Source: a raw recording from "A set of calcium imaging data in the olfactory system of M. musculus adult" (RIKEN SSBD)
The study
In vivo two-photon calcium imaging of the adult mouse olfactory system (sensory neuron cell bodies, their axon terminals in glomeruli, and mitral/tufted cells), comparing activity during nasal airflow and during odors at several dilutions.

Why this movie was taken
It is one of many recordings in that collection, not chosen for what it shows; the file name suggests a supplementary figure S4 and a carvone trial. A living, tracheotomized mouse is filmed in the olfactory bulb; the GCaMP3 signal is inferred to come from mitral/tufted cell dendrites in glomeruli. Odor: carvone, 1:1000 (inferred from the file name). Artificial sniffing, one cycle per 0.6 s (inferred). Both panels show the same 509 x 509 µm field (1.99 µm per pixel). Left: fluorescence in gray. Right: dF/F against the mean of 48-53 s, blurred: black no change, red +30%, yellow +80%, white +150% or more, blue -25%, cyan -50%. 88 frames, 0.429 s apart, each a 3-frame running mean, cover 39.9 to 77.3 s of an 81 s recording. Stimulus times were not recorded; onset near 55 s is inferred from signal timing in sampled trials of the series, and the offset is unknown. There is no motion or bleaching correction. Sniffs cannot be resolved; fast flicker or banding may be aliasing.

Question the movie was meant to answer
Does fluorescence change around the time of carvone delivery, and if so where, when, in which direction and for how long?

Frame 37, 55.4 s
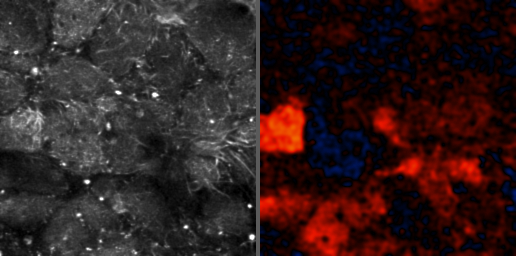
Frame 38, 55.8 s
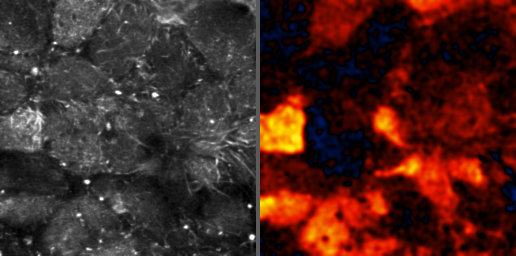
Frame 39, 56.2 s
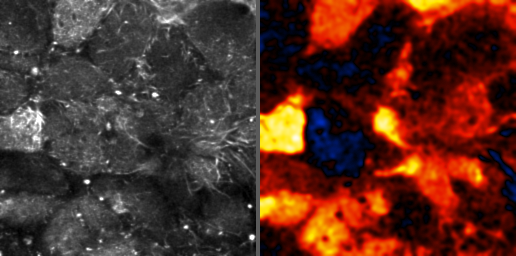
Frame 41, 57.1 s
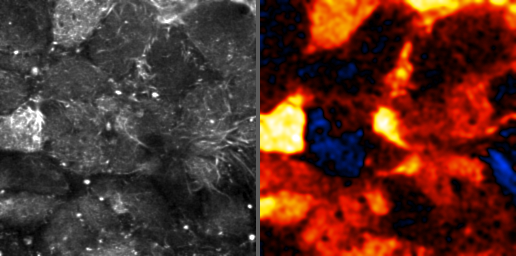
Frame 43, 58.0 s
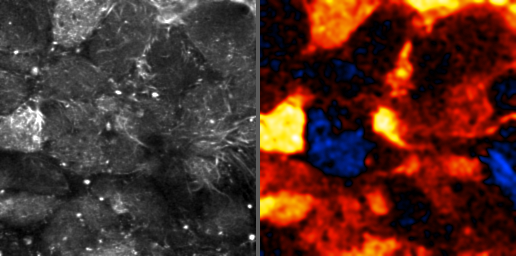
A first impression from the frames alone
A glomerular cluster falls below reference next to the strongest responder, without tracking that neighbour's drive. Seen: while the left-edge glomerulus climbs to about 115% and then loses about half its response, the lower part of the adjacent cluster deepens to about 9-11% below reference by 58-64 s and stays near 10% low, with a sharp shared border. The upper inner part flips between reference and low on its own schedule. Known: periglomerular and short-axon cells can inhibit mitral/tufted cells of weakly driven glomeruli. Inference: inhibition that simply scales with the nearest excited glomerulus does not fit. Slow or more distant inhibition, or loss of ongoing input, fits better. The split inside the cluster suggests that more than one glomerulus is under separate control. The notes report a similar fall in two further trials.

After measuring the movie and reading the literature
Carvone dims one glomerulus beside a bright one
When the mouse smells carvone, one scent-processing unit in its olfactory bulb dims by about 12% in all three trials, next to a brightly responding unit; the part that behaves differently is a second unit, and whether the dimming ignores the bright neighbour's fading cannot be settled from three trials.

What cannot be claimed comes first. The reader argued that inhibition scaling with the nearest excited glomerulus does not fit. When a held-out trial is predicted from that neighbour, an immediate linear link does almost as well (error 2.74%) as slow or saturating links (2.56-2.65%), against 5.0% for no link. Three trials cannot choose between them, and no air-only, drug or sensory-terminal recording is available. The mechanism is untested.

What is seen is solid. A glomerulus gathers the dendrites of mitral and tufted cells fed by one receptor type. Spontaneous fluctuations before odor divide the cluster into two sharp domains: an L-shaped unit, made of the lower part and outer strip, and a separate upper inner unit. In 3 of 3 trials carvone lowers the L-shaped unit by 9-13% early and 12.6-14.5% late, outside each trial's pre-odor range, with partial recovery afterwards. Registration does not change this and lateral drift is at most 0.35 pixel. The upper unit is affected little or oppositely at first and is lowest after odor, in 3 of 3. So the reader's split is two glomeruli.

Does the dimming ignore its neighbour? The neighbour loses 26-36%, not half. The late-to-early ratio of the L-shaped unit is higher than the neighbour's in 3 of 3 trials, raw or with a ramp correction. Against this, the unit was already drifting down before odor; removing that trend by extrapolation makes trials 1 and 3 decline, though it overcorrects after odor. The strip nearest the neighbour shrinks late in all three. A 10% light bleed would turn the mild deepening into mild decline. Deepening itself is raw in 2 of 3.

I also found a 0.66 Hz rhythm, the expected alias of the inferred sniff, which falls from about 2.9% to 2.0% in the L-shaped unit in 3 of 3 trials. It falls as much or more in a glomerulus that does not dim, so it is no signature of suppression. It only shows that the unit is not silenced.

Averaging and display matter. Frames are 3-frame means, which blur onset and shrink the rhythm; the reference window sets the zero, and earlier windows give larger falls; clipping touches 2.4% of the neighbour's pixels; the unsubtracted offset and 8-bit gray scale make percentages approximate. None of these produces a fall confined to one functional outline.

Nearest opened paper: PMC11908152, with suppressed mitral/tufted glomeruli among excited ones. PMC8059884 ties such suppression mostly to reduced drive, and PMC6367436 finds inhibition unrelated to distance up to 1 mm. What remains is one good example in one field. The likely source paper could not be read.

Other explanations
1. L simply follows the neighbour, with a slow fluorescence decline added: not excluded. For: linear prediction nearly as good as any other; trend-corrected trials 1 and 3 decline; the strip shrinks. Against: raw and ramp-corrected late/early ratios of L exceed the neighbour's in 3/3. About 35%.
2. Slow decline or bleaching alone: L drifts down before odor in 3/3, and a bright spot just below it falls 5.9/8.3/6.5% and stays 5.9/8.3/5.8% low. It cannot make the onset step or recovery, but contributes to late depth.
3. Scattered light: subtracting 2, 5 or 10% of the neighbour makes L deeper (at 10%, -25.6 to -23.1, -28.9 to -27.0, -30.3 to -25.0), turning mild deepening into mild decline, still less than the neighbour's. True bleed unknown.
4. Floor (activity silenced): about 70% of the 0.66 Hz swing persists, against complete silence; partial saturation remains possible.
5. Motion or focus: lateral shift at most 0.35 px and registration changes nothing. Texture in the cluster falls to 0.79 against 0.92-0.95 in a quiet area, compatible with dimming but also with focus change. About 4%.
6. Blood volume: five chosen puncta changed +5.7 to -8.3% during odor, too mixed to exclude a small contribution; fast onset and functional outline argue against it as the main cause. About 5%.
7. Reduced input at the receptor or sensory terminal: fits, not separable here.

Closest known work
Nearest: PMC11908152 (passages opened). M/T glomeruli in awake mice, suppressed ones in the same field as excited ones; suppression scales with excitation across concentrations. It also cites Economo et al. 2016 as finding that the amount of excitation poorly predicts the amount of suppression. Differs: concentration, not time within a trial.
PMC8059884 (passages opened): suppressive M/T calcium in 1.8% of glomerulus-odor pairs under anesthesia; suppression mostly accompanied by reduced glutamate; no surround inhibition seen.
PMC6367436 (passages opened): lateral inhibition from a few unorganized glomeruli, constant up to 1 mm; optogenetics and spikes.
PMC6597857 (passages opened): inhalation-linked suppression in M/T cells.
PMC7378796 (passages opened): sniff-locked GCaMP signals in M/T cells.
PMC13116878 (passages opened): glomerulus-specific basal activity, partly airflow-driven.
PMC7335155 (passages opened): inhibitory responses in sensory terminals.
PMC6474342 (Economo et al. 2016): tried, not open. PMC7443284: tried, not open.
Left as new: only this example of a suppressed glomerulus abutting a strong responder and a third unit with mostly post-odor dimming.

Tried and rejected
- Non-tracking as proof against linear inhibition: withdrawn after held-out prediction.
- Reduced sniff-locked swing as a mark of suppression: withdrawn. L falls in 3/3, but so does the glomerulus above (1.14 to 0.60, 0.81 to 0.60, 1.04 to 0.31), whose mean hardly changes; an undimmed area below is unchanged or up (1.26/1.24, 1.89/2.12, 1.50/1.53), U is mixed, and the excited top glomerulus rises. Bleed does not make L's fall: the neighbour's rhythm is in phase, so removing it lowers L further.
- Lower shared covariance during odor in L (0.45 of before): not specific, 0.23 above it and 0.32 in a quiet area.
- One unit: rejected.
- Seed maps during odor: dominated by the left glomerulus; lower-to-U correlation rises then to 0.49/0.58/0.29, so odor-period correlations were not used to define units.
- Field-wide puncta control: contaminated by active structures.
- Lagged correlation with every excited glomerulus: not run; three similar trials cannot identify a source.
- Drug block, air-only trials, sensory-terminal imaging: cannot be run.

